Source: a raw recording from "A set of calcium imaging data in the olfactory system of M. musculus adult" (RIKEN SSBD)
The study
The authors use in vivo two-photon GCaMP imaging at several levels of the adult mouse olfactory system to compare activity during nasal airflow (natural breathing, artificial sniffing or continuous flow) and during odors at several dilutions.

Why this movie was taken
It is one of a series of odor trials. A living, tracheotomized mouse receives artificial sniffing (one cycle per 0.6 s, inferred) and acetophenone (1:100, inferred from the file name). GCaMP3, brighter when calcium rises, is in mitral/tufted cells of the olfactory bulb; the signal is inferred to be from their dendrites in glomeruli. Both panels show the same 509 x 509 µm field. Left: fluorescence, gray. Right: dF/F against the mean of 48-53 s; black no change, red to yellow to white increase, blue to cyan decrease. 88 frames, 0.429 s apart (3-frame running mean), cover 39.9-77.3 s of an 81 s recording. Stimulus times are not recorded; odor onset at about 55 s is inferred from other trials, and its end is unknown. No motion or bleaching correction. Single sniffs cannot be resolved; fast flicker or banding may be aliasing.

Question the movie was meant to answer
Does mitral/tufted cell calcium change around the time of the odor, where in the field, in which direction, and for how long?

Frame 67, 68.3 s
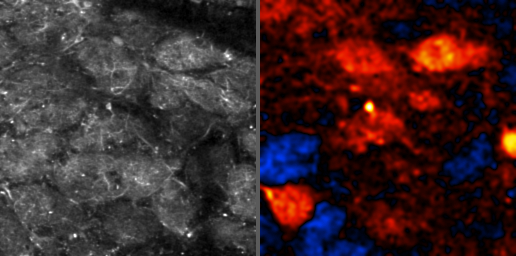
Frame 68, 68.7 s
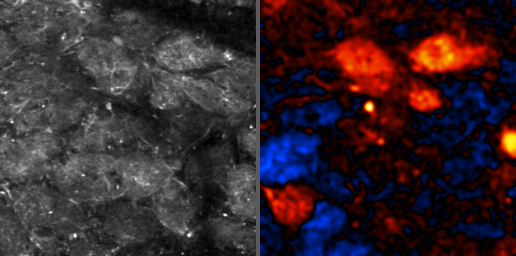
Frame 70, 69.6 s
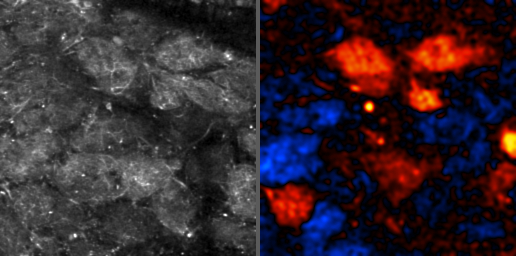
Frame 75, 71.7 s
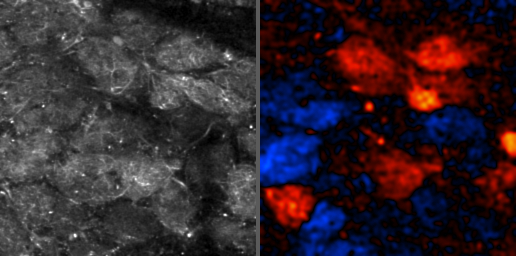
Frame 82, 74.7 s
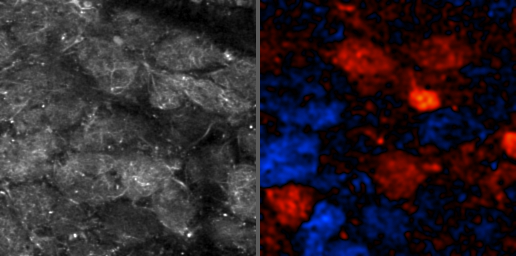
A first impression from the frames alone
Small glomerulus nearly silent during odor switches on afterwards and stays elevated to the end. Seen: apart from a small internal spot, this glomerulus stays near reference among strongly excited neighbours at 55.8-66.6 s. It rises within its outline from 68.3 s, is brightest around 71-72 s (about 44% per the notes), and is still clearly raised at 77.3 s, when the dim neighbour below it is under reference. Inference: this is not a brief rebound. The channel has moved to a higher level of spontaneous or airflow-driven activity for at least 9 s, a possible trace of the past odor. Lasting disinhibition, residual odor at a high-affinity receptor or a metabolite, or altered airflow response could each do this.

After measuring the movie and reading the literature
Glomerulus quiet during odor activates after odor ends
In three of three trials with the same odor in one field, the core of one small mouse olfactory-bulb glomerulus was almost unresponsive late in the odor, brightened within about a second of the odor's apparent end and then faded partly, still being well above baseline nine seconds later.

Some tests that the claim needs could not be run: no blank-valve trial, dose series, sensory-input movie or recording past 77.3 s was available. The cause is therefore untested.

What is seen is solid but narrow. One small glomerulus at panel position (165, 99) lies among strongly excited neighbours during acetophenone, and late in the odor its core is only 2-7% above reference. As the neighbours collapse it brightens, reaching half height at 68.3-68.5 s and peaking at 75-81% on the gray panel (about 50% on the color panel) at 70.4-72.1 s. This happens in 3 of 3 trials of the same field. At 75.6-77.3 s it is still 40-53% above reference.

It is one of 3 regions out of 18 that rise after the odor in all trials, and the only one near null beforehand. Its upper part is not null: 37-49% at onset and 20-26% late in the odor. The core also has a 17-28% onset bump; a nearby inactive gap matches it in two trials but not the third.

Drift, saturation, repeated frames and spill-over do not explain the late rise. Slow indicator decay does not either, as three strong neighbours fall within about 1.3 s. The 3-frame averaging blurs onset order but cannot create a 9-s signal, and the rise is present in absolute gray values. The excerpt hides how it ends.

The first reader's interpretation holds only in part. The response is long, but it declines from its peak in 3 of 3 trials, to 56-69%, and baseline is low before each odor. After 74.2 s the slope is not distinguishable from zero, and plateau fits are as good as decay to zero. A lasting level is neither shown nor excluded.

Two mechanisms remain close. Residual odor at a sensitive receptor fits the slow, glomerulus-specific decline. Release from suppression fits the timing, but after gap subtraction the target is slightly above baseline during odor, and two visibly suppressed regions do not rebound strongly. A clean-air or valve effect is not excluded.

The source paper could not be read; the record has no text. The nearest opened paper, Moss et al. 2026 (PMC13066794), reports distinct OFF glomeruli in mitral/tufted dendrites, with acetophenone among the odors and odor information lasting 10 s or more. Its anticorrelation of ON and OFF patterns is not seen here (pixel r 0.13-0.17). OFF juxtaglomerular cells (PMC3578271) and slow post-offset glutamate input (PMC8059884) are also in print. What remains new is one example under imposed airflow (inferred), which makes sniff bursts, a known confound (PMC3610170), an unlikely cause.

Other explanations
1. Late odor drive: odor falling into the excitatory range of a sensitive receptor whose output is limited at high dose (about 40%). For: slow decay, different rates per glomerulus, small onset transient larger than the gap's in _7, and 37-49% in the upper part of the glomerulus. Against: onset transient is weak and may be spill-over in main and _9. No dose series or input imaging.
2. Post-inhibitory or circuit disinhibition (about 30%). For: onset coincides with the collapse of excited neighbours. Against: after gap subtraction the target is slightly ABOVE baseline late in the odor (+0.010 to +0.031, 1-2.7 SD, 3/3), so no suppression is seen; two regions that are suppressed by odor do not rebound strongly: lower-left stays at -19 to -31%, dark stripe is at -6 to +12%. Balanced excitation and inhibition could still hide it.
3. Clean-air valve, flow or contaminant effect (about 15%). Selective for 3 of 18 regions, but no blank trial.
4. Lasting new activity level (about 10%). For: plateau fits are as good and late slopes are near zero. Against: partial decline 3/3 and low baseline before each trial; only 9 s are seen.
5. Motion, focus, spill-over, slow indicator, display processing (under 5%).
6. Sniff change: unlikely with artificial sniffing (inferred); not measured.
Rivals 1-4 describe causes or fates and may combine.

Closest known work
PMC13066794 (opened in part; Moss et al. 2026): nearest. Two-photon GCaMP6f of mitral/tufted glomerular dendrites, acetophenone among the odors. Same: distinct ON and OFF glomeruli; odor decodable for 10-15 s after single and 55 s after repeated presentations. Different: awake, freely sniffing mice, 5-s or 1-s odor; ON and OFF patterns anticorrelated, whereas pixel maps here are weakly positive (0.13-0.17).
PMC3578271 (opened passages): OFF and inhibited responses in juxtaglomerular neurons; OFF latency follows odor duration. Other cells, brief odors.
PMC8059884 (opened passages): glutamate input to M/T dendrites includes increases returning slowly to baseline after offset; supports input-side persistence, though not a null-then-OFF case.
PMC3610170 (opened passages): apparent offset responses can come from sniff bursts in awake mice.
PMC11908152 (opened passages): M/T output of sensitive glomeruli can fall at high concentration; supports rival 1, no offset result seen.
PMC8127944 (opened passages): cites excitatory rebound in tufted cells after inhibition.
PMC3761593 (Patterson 2013, odor afterimage): not available; known only by title.
Left as new: one nearly null glomerulus with a slow OFF response under imposed airflow.

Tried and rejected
Rejected: drift, duplicated frames, saturation; spill-over as source of the late rise; slow indicator decay; strict inversion of the odor map (pixel r 0.13-0.17); ROI choice for the late rise (five placements or sizes in the core give 64-77%; an upper one gives 38-43% and is not null during odor). 
Corrected on recheck: I first called a lasting plateau rejected; the fits do not exclude it. 
Not testable: blank valve, other odors or doses, sensory input, measured sniffing, time beyond 77.3 s.
Processing: the 3-frame running mean (about 1.3 s) can shift or blur timing by roughly 0.4-0.9 s, so the order of onsets is uncertain, but it cannot make a 9-s rise. The excerpt (39.9-77.3 s) hides the final course. Reference division can scale dF/F, but the rise is present in absolute gray values.

